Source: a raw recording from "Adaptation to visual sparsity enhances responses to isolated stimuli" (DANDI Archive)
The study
The authors image genetically targeted neurons of the motion-vision pathways in the optic lobe of living, head-fixed Drosophila by two-photon microscopy while the fly views light and dark patterns. They ask how these neurons adapt to stimulus sparsity, that is, whether contrast changes are rare and isolated or dense.

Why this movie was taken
It is one of many recordings across cell types (others include Mi1 and Tm3), collected to compare responses to visual stimuli. Nobody chose it for what it shows; it may be uneventful. A female, 2-7 days old, expresses GCaMP6f (brighter = more calcium) in a SPARC-labelled subset of direction-selective T4/T5 neurons. One optic-lobe plane is shown. Top: fluorescence, background-subtracted. Bottom: difference from each pixel's clip median (grey none, white brighter, black dimmer). The clip is one minute, starting 14.5 min into a 17 min recording: 195 frames, each averaging 4 raw frames, about 0.31 s apart at the stated 13 frames/s (the file also carries a conflicting rate of 3). Stimulus identity and times, spatial scale and orientation are not recorded. Images are smoothed; speckle is photon noise, paired black and white edges may be tissue motion, and faint stripes may be stray stimulus light. No motion or bleaching correction was added for this clip; the authors' motion correction left blank borders, which were cropped or filled.

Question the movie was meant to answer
Does calcium in the labelled T4/T5 neurons change during this minute of the visual stimulation experiment, and if so where, when and in which direction?

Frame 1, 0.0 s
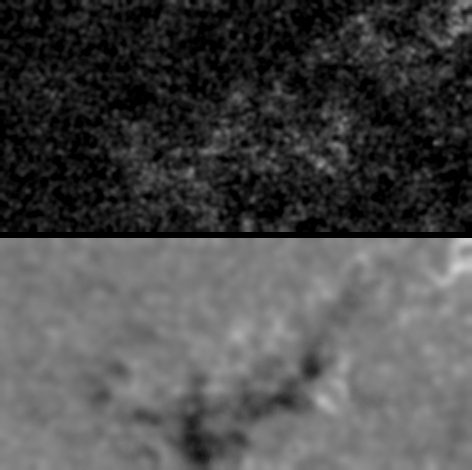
T4 and T5 are the fly's first strongly direction-selective motion neurons. From other work, T4 dendrites in the medulla read moving light edges through inputs including Mi1 and Tm3, while T5 dendrites in the lobula read moving dark edges. Both compare signals from neighbouring points in visual space with different delays, and send cholinergic axons to four lobula plate layers, one per preferred direction. When excitation outweighs inhibition, the cell depolarises, calcium enters through voltage-gated channels, and GCaMP6f brightens over tenths of a second and fades somewhat more slowly. The experiment asks how sparse or dense contrast changes reset these responses.

At the start of this clip, the SPARC-labelled neurites are dim, showing only diffuse patches along an oblique band, with more signal toward one corner; I cannot tell dendrites from terminals here. Much of the band sits below its own clip median, so calcium may be lower now than it typically will be over the minute. However, brighter fragments lie right beside the dark band, and this pairing suggests the tissue is displaced or at a slightly different depth, which could produce much of the same deficit. A single frame cannot separate these, and no response to a stimulus can yet be claimed.

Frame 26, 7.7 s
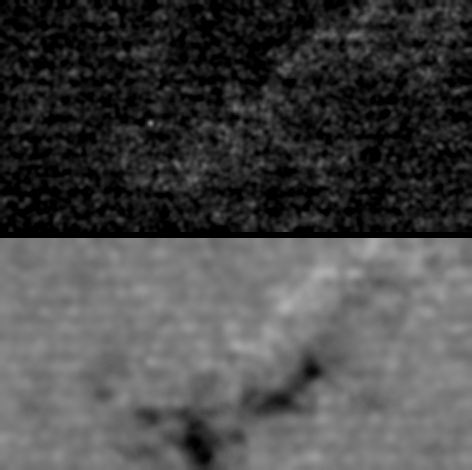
The labelled T4/T5 neurites show no calcium rise that holds its place over these eight seconds. The same oblique set of processes stays below its clip median in every frame sampled, far longer than a GCaMP6f transient takes to fade, so this is not the tail of one response. Either these neurites stay at low calcium, or the tissue that normally fills this part of the plane is displaced or out of focus.

Displacement now looks more likely. The bright ring-like fragment near the upper corner fades and reappears in different positions, and at 7.7 s a diffuse brighter strip runs alongside the dark band rather than on it. Patches near the band also come and go between samples. Brief calcium signals in separate T4/T5 branches could contribute, since neighbouring cells view different points in space, but calcium should brighten a fixed branch, not move it. Faint, evenly spaced stripes recur in many samples from 0.3 s onward. They are probably stray light from a display that was active throughout, and cannot be read as neural activity.

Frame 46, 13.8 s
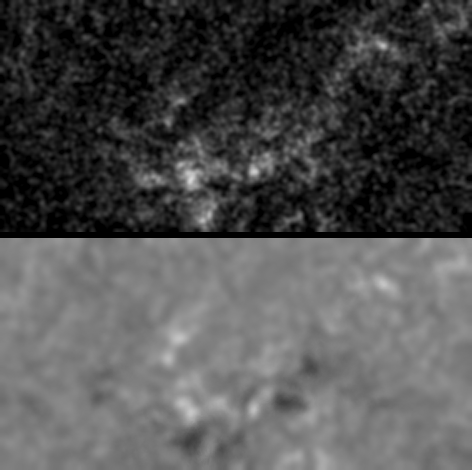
The labelled T4/T5 neurites come back into view in stages over about 1.2 s, most likely because the brain is moving back toward its usual depth. Almost no labelled structure is visible at 10.8 and 11.7 s. A compact spot above the band is bright at 12.9 s, the clump and its side arm reappear at 13.2 to 13.5 s, and the band's middle fills in only at 13.8 s, when the spot is much weaker.

A GCaMP6f transient could rise and fall as fast as the spot does, so a local calcium event there remains possible. However, different structures appear at 8.6, 9.8, 12.9 and 13.8 s, as expected if the optic lobe moves through a thin focal plane. This weakens the earlier alternative of sustained low calcium: the neurites were probably out of plane, and their calcium then is unknown.

The stripes that marked the first 12.3 s are gone from 12.6 s, just as signal begins to return. If they are stray stimulus light, the display changed at that moment, so the return may be tied to vision, either through the T4/T5 cells or because the fly moved when the scene changed.

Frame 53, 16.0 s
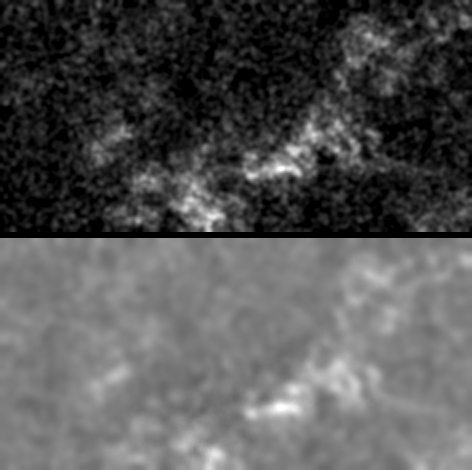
The labelled T4/T5 neurites are now back in the plane as a nearly continuous band, and at 16.0 s much of it sits above its clip median for the first time, with little paired dark left beside it. This is the best candidate so far for a real calcium rise, since pure sideways displacement should leave a matching deficit.

I still favour returning tissue as the main cause. The gain builds unevenly over about two seconds, and the brightest stretch changes shape and place along the band (14.8, 15.4, 16.0 s). Meanwhile the isolated fragment above the band fades by 14.5 s and another cluster appears to the side, as if the focal plane were crossing different branches. Because the median includes badly placed frames, good focus alone could exceed it. A moving stimulus could recruit neighbouring T4/T5 cells in sequence, but without its timing that is only a guess. A rise and decay while the band holds still would support calcium.

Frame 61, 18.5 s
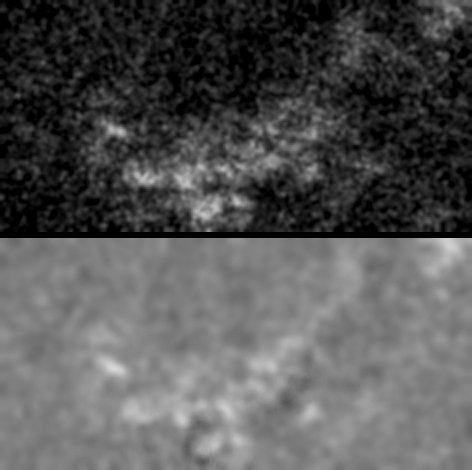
The labelled T4/T5 neurites do not pass the test set at 16.0 s: the bright stretch of the band never rises and decays while the tissue holds still. It keeps a similar shape at 16.3, 16.9 and 17.5 s, so for about 1.5 s much the same branches were probably in view. At 17.2 s, however, it turns diffuse while a clump at the band's lower end flares, and one sample later the earlier pattern is back. GCaMP6f could dim and brighten nearly this fast, but a matched switch in shape and back better fits a brief jerk of the brain.

By 18.2 s the bright stretch has given way to broad, weak signal with dark gaps along the band, and at 18.5 s bright and dark patches lie side by side. The loss therefore probably reflects another shift in position or depth rather than calcium clearance. Elevated calcium in that stretch before 17.5 s remains possible, but its decay cannot be measured.

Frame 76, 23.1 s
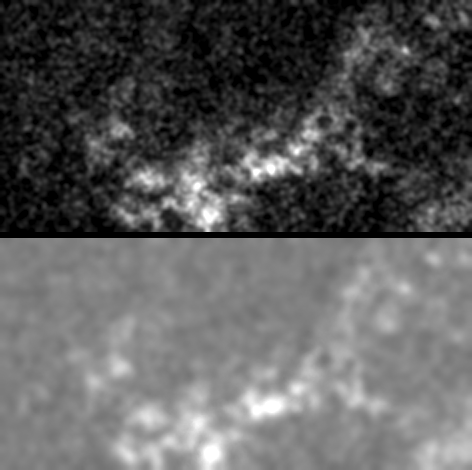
The labelled T4/T5 neurites stay mostly above their clip medians through this interval, but different branches take turns being bright, which still fits tissue moving through the focal plane better than one shared calcium response. A thin process beside the band is already clear at 19.1 s, appears forked at 21.5 s, is faint at 22.2 s, returns at 22.8 s and is shorter and fading at 23.1 s. It is probably a fine neurite entering and leaving focus, though calcium in that branch could also reveal it.

The stem at the band's lower end is bright at 19.1 s, falls to or below its median at 20.3 s and again from 21.5 to 22.2 s, each time as the clump's core brightens above it, and is strong again at 22.5 to 23.1 s. Core and side arm are strongest at 22.2 s, when the rest of the band is smeared. Because the 19.1 and 23.1 s patterns broadly match, the brain may have returned to nearly the same depth. Between those samples the band's middle stretch looks stronger and its upper junction weaker. Such local differences could be calcium in separate cells, but two imperfectly matched samples cannot show it. The widespread gain at 23.1 s has little paired deficit, making it a candidate rise only if it now decays in place.

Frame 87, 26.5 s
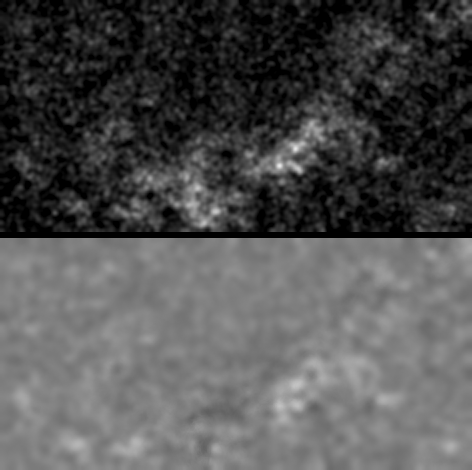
The labelled T4/T5 neurites lose most of the widespread gain seen at 23.1 s while the band stays roughly in place, so this is the closest the clip has come to a decay that could be calcium. It is not a clean one. The lower clump and its side branches dim within 0.6 s while the middle stretch stays bright. The clump's stem then returns to its full 23.1 s brightness at 24.9 s, and the middle stretch partly recovers by 25.2 s, before both fade again to 26.5 s.

The 23.1 and 25.2 s patterns broadly match, yet at 25.2 s the clump's core and side arm are back near their medians while the stem and middle stretch stay raised. Falling calcium in some branches could explain that, but so could a small depth difference, and the changing fine shape between samples still favours movement as a large part of the flicker. A second calcium rise in the stem at 24.9 s is only a guess.

By 26.5 s the band remains visible yet sits near its median, with slight dark patches at the lower clump. The tissue is probably close to its usual position, which supports displacement as the cause of the early deficit.

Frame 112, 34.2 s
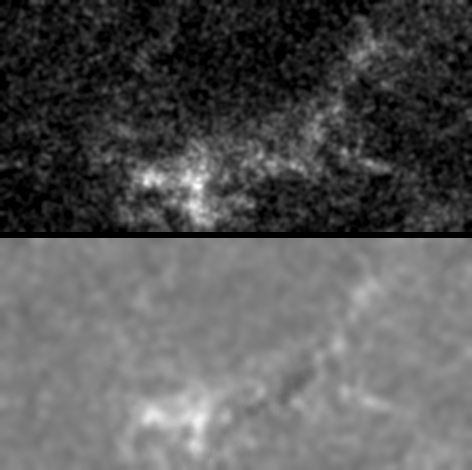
The labelled T4/T5 neurites trade signal between two parts of the band, and recurring views of the tissue explain this better than a shared calcium response. At 27.7 and 30.2 s the middle stretch shows nearly the same row of bright beads while the lower clump is weak; between them, at 28.9 s, the clump is bright and the middle stretch has a flatter shape. The brain is probably shifting between similar depths, so the near-median band at 26.5 s was not a settled position.

From about 30.5 to 30.8 s the clump narrows into an upright process, and at 32.9 s its core and side arm brighten together as the thin process beside the band becomes clear. At 33.5 s the clump blurs while the middle stretch brightens. The upright clump and arm are back at 33.8 s, and by 34.2 s the middle stretch has fallen to or below its median. That could be calcium falling in the middle branches while the clump's stays raised, but the upper band strengthens and the middle beads lose their form, so a tilt or depth change remains likelier. A swap completed and reversed within 0.6 s also fits a small jerk of the tissue better than calcium in two sets of branches.

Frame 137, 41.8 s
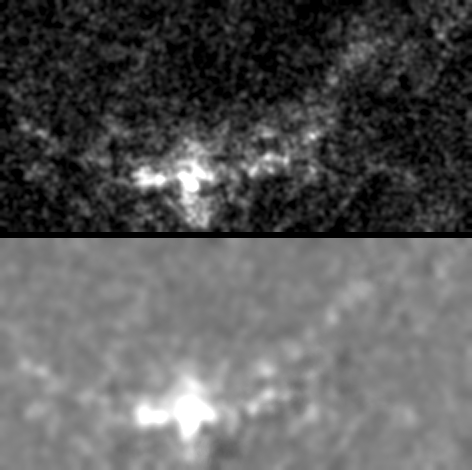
The clump at the band's lower end and its side arm now give the strongest signal of the clip so far, and a local calcium rise in these T4/T5 branches has become a candidate, though not a gradual one. The clump's core has flickered well above its median since 37.5 s, with peaks at 39.1, 39.7 and 40.6 s. It sinks to about half of its final gain by 41.5 s and then jumps to its highest level within one 0.3 s sample. The arm jumps with it, while the stem below and the upper middle stretch dim and only a small dark patch lies beside the clump. Calcium confined to some branches could do this, as could a plane settling on the core.

The tissue was still moving: at 40.6 s the band and the thin process beside it are clear, but both have faded by 41.8 s. Even so, the clump's pattern at 41.8 s matches 40.6 s well, and there the core was already almost as bright, which favours a return to one depth. The sample at 41.5 s argues the other way: the same faint neurite beyond the arm is visible, yet the core is much dimmer. The fine pattern matches less well between those two samples, however, so the plane may have shifted. Decay of the core in place would strengthen the calcium reading.

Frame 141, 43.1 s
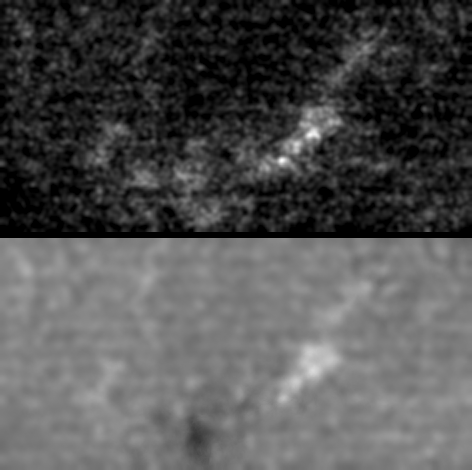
The labelled T4/T5 neurites lose the strong signal at the band's lower clump, but not as the clean decay in place that would have confirmed a calcium response. The core and side arm peak at 42.2 s. At 42.5 s the core is still bright but narrower while the stem below flares and small side branches appear. Most of the signal is gone one sample later, at 42.8 s, as the middle stretch brightens, and by 43.1 s the stem is below its median while the upper middle stretch is sharp and beaded.

This core-to-stem-to-middle handover best fits the focal plane sweeping through tilted tissue. A local calcium rise remains possible: faint arm and core patches persist near their old places, arguing against a large sideways shift, and GCaMP6f can fade substantially within a few tenths of a second. The clump candidate is weakened, not excluded.

The faint stripes, absent since 12.6 s, return at 42.8 s, in the same sample as the loss. In a Mi1 recording from the same study, matching stripes stop in the sample where Mi1 calcium starts a sustained rise, so they probably follow the display. The loss may therefore be linked to a change in what the fly saw, either as falling T4/T5 calcium or because the fly moved.

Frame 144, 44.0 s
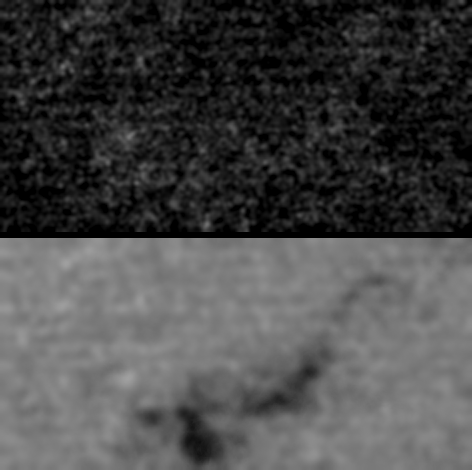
The labelled T4/T5 neurites drop almost entirely out of view within 0.9 s, most likely because the brain moves through and beyond the focal plane. The middle stretch loses its sharp beads by 43.4 s, when its upper end is a blurred ring-like patch and the part below is already falling under its median. Only haze remains at 43.7 s. By 44.0 s the deficit traces the lower clump, its side arm, the middle stretch and the thin upper process, with little paired brightening, which suggests a change of depth more than a sideways slide.

GCaMP6f can lose much of a transient this fast, so calcium may have fallen in the middle stretch too. But decay alone should dim the beads without rearranging them, and should leave resting fluorescence; separate branches also vanish together, as at 10.8 to 11.7 s. The core-to-stem-to-middle handover now looks more like the start of this same sweep, further weakening the clump's decay as a calcium signal. Calcium in the missing neurites is unknown.

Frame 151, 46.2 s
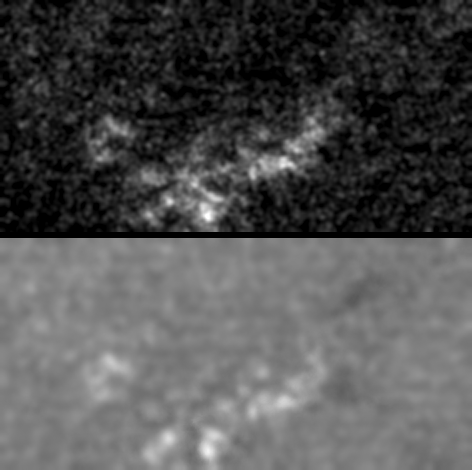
The labelled T4/T5 neurites return within about 1.5 s after being absent through 44.6 s, which supports the reading that the brain had left the focal plane rather than that calcium had collapsed in every branch. Only haze marks the middle stretch at 44.9 s. The middle stretch comes back first, as a beaded row at 45.2 s, while the clump and arm are still missing. At 45.5 s that row has dimmed, and the upper band, side branches and a ring-like fragment beyond the arm are visible. The clump flares at 45.8 s as the upper middle stretch drops below its median, and at 46.2 s the clump shrinks while the whole middle stretch brightens.

A shared calcium rise should brighten fixed branches together, whereas these exchange signal between neighbouring samples, so the tissue is probably still swinging through depth. The fragment was faintly visible at 44.3 s while the band was missing, so it probably lies at a different depth. The clump's flare could include a brief calcium transient, but its changing shape leaves that unproven. The stripes continue as the band returns, so the display state that began at 42.8 s does not by itself hide these neurites.

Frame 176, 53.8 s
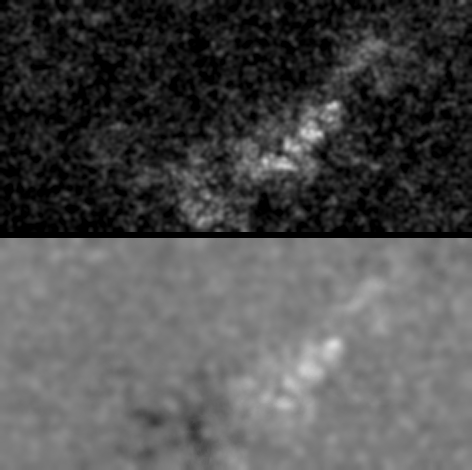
The labelled T4/T5 neurites keep swinging through and across the focal plane, so their alternating signal still cannot be read as one calcium response. The middle stretch falls below its median at 47.4 s, is bright again in a different shape at 48.6 s, and at 49.8 s lies between dark patches along the clump side and upper band. That pairing suggests a sideways shift as well as a depth change. The clump drops far below its median at 49.2 s and again near 50.5 s.

The clump's core and side arm jump from below their medians at 51.1 s to a flare at 51.4 s, in much the same shape as at 41.8 s but with only about half the gain. This recurrence may be a return to a similar depth, or a second local calcium rise. The core then falls step by step to its median by 52.6 s while the arm and stem stay near their old places, which makes falling calcium there plausible. But the stem flares at 51.7 s, the arm's dimming is uneven, and the middle stretch brightens and changes shape meanwhile. By 53.8 s the upper beads and thin upper process strengthen as the clump and arm drop below median, a handover that again favours movement.

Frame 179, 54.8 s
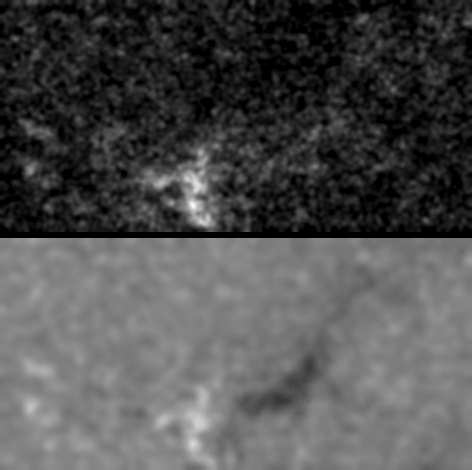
The labelled T4/T5 neurites hand signal from the middle stretch back to the lower clump within about a second, most likely as the brain swings through the focal plane again. The middle beads blur and dim by 54.2 s while the clump and arm fall further below their medians. By 54.5 s little of the band remains, and the arm and core reappear weakly, slightly offset. At 54.8 s the clump is bright and upright, as at 32.9 to 34.2 s, while the middle stretch sits well below its median.

The last step could include calcium. Faint patches beyond the arm hold almost the same positions at 54.5 and 54.8 s, so the plane may have changed little while the clump brightened sharply, and GCaMP6f can rise this fast. But the arm and core also shift slightly and sharpen, so better focus explains much of the gain. These patches appear as the band disappears, as the fragment did near 44.3 s, supporting a depth difference.

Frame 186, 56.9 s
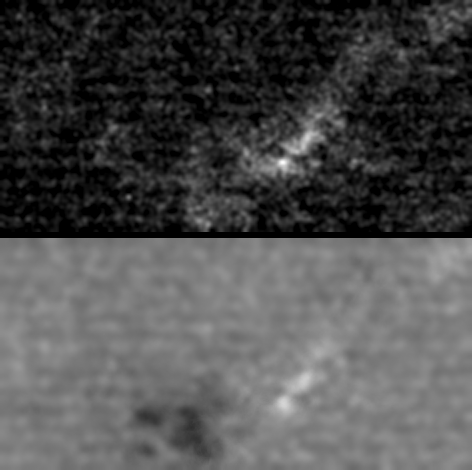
The labelled T4/T5 neurites again hand signal from the lower clump to the middle stretch, but this time the two overlap. At 56.0 s the clump's lower part, the middle stretch and the thin upper process are all above their medians, with little paired deficit. A shared calcium rise could do this, but so could a plane that catches the whole band at once. I favour the second, because the band flattens and its side processes change by 56.3 s, and bright and dark patches lie together at 56.6 s. By 56.9 s the clump and arm are well below median while the middle beads are sharp.

The side arm offers a smaller calcium candidate: it brightens from 54.8 to 55.1 s and weakens by 55.4 s, nearly in place, at a speed plausible for GCaMP6f. However, the patches beyond it vanish during its gain, and the middle stretch then starts to return, so depth was probably changing. No separate response is established.

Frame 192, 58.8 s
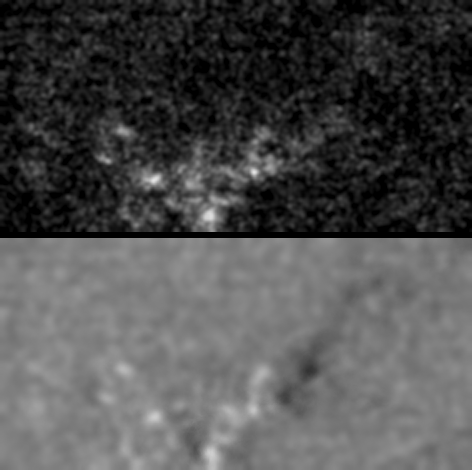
The labelled T4/T5 neurites run through a broadly similar sequence twice, about 1.2 s apart, most likely because the brain is moving back and forth through the focal plane. Sharp middle beads at 56.9 s give way to a dim band with patches beyond the arm at 57.2 s, then a bright clump and stem at 57.5 s. The middle stretch brightens in a different shape at 57.8 s. Beads are sharp again at 58.2 s, a dim band with patches follows at 58.5 s, and the clump returns more weakly at 58.8 s. The order from patches to clump to middle stretch also matches 45.5 to 46.2 s.

Two passes are too few to call this a rhythm: neither clump nor middle stretch shows a repeat at this interval since 45 s, and other stretches resemble each other as closely. The view has, however, changed more from sample to sample since 45 s than it did from 14.5 to 42.5 s. In other flies, pulsing head muscles and feeding movements displace the brain, so either is a plausible but unseen driver; faster motion could also be undersampled. A repeating stimulus could drive cyclic calcium, but it would not rearrange the beads or make distant patches reappear as the band dims. Almost at the clip's end, calcium responses remain neither shown nor excluded.

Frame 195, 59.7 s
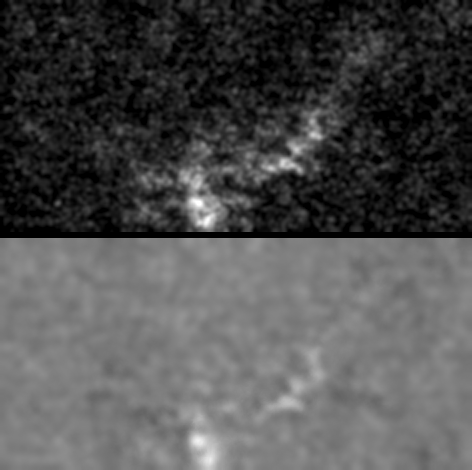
The labelled T4/T5 neurites end the clip back near the focal plane, with the lower clump and middle stretch visible together, most likely because the brain has swung back toward its usual depth. At 58.8 s the middle stretch lies beside its own deficit and the patches beyond the arm are bright. By 59.1 s those patches have faded and the clump and beads are sharp. At 59.4 s everything smears and shifts, then at 59.7 s much the same pattern returns.

Between the matching views at 59.1 and 59.7 s, the clump's stem stays bright while the core above it and the side arm weaken and the upper middle stretch strengthens. Differing calcium in separate branches could do this, but so could a slight tilt. A third pass of the sequence does not follow: it should have brought a dim band with patches around now, which argues against a steady rhythm. Across the minute, movement dominates, and calcium responses remain possible but unproven.

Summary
T4/T5 neurons compare delayed signals from neighbouring points in visual space. From other work, T4 reads light edges and T5 dark edges, and depolarisation admits calcium that brightens GCaMP6f. Here the labelled neurites form an oblique band with a beaded middle stretch, a lower clump (core above, stem below) and a side arm.

Most of the band was below its median until about 13 s (see 0.0 s), probably because the tissue was displaced. It returned in stages from 12.6 to 16.0 s. From then to 42.5 s the view was comparatively steady, alternating between stretches with a strong core and arm (for example 19.4 to 22.8 s and 37.5 to 42.5 s) and stretches with a weak core and arm (23.1 to 32.6 s). The core and arm gave their strongest signal at 42.2 s and had largely faded by 42.8 s. The band vanished near 44.0 s and returned by 46.2 s. Signal then passed repeatedly and faster between clump and middle stretch: the beads dominated at 53.8 s, and both were visible at 59.7 s. Because their shapes changed as the signal moved, brain movement through the focal plane probably dominates, with any calcium changes hidden within it.

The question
The movie does not establish whether calcium changed, so it answers the question at most partly. GCaMP6f signal clearly rose and fell, but no branch rose and decayed in a verified, stable plane. In another T4/T5 recording from the study, by contrast, fixed neurites brighten and fade over several seconds while keeping their shape. The best candidate rise here is in the clump's core and side arm, a jump between 41.5 and 41.8 s with little paired deficit. The core had been almost as bright at 40.6 s in a similar view, and its loss by 42.8 s came with a shift to the stem and middle stretch, which weakens it. The core's flare at 51.4 s and stepwise fall by 52.6 s, and the arm's brief gain at 55.1 s, are smaller candidates. Low signal at 0.0 and 44.0 s cannot be read as low calcium. Stimulus times are not recorded, but faint stripes, probably stray display light, stop at 12.6 s and resume at 42.8 s, within a sample of the band's return and of the start of its loss. That hints at a visual link, direct or through fly movement, without showing a T4/T5 response.

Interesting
First, the stripes were absent for 30 s, and in that time the band was steadiest and brightest; with the stripes on, it was missing or shifting. In a Mi1 recording from the study, matching stripes stop as Mi1 calcium rises. I am fairly confident that the stripes follow the display. That the fly moves more in one display state rests on two transitions, so my confidence there is low to moderate. The display log, with video of the proboscis and legs and fast volume imaging, would test it.

Second, the clump and side arm flared at 41.8 to 42.2 s and, about half as strongly, at 51.4 s. This could be calcium confined to certain cells or branches, or a return to one depth. My confidence in calcium is low. A calcium-insensitive red marker in the same neurons, with repeated stimuli of known timing, would separate them.

Third, the middle stretch showed recurring beads (27.7, 30.2, 53.8, 56.9 s). They could be synaptic swellings or several neurites cut across. I am fairly sure the structure is real but not what it is. A high-resolution stack with a presynaptic marker would identify it.

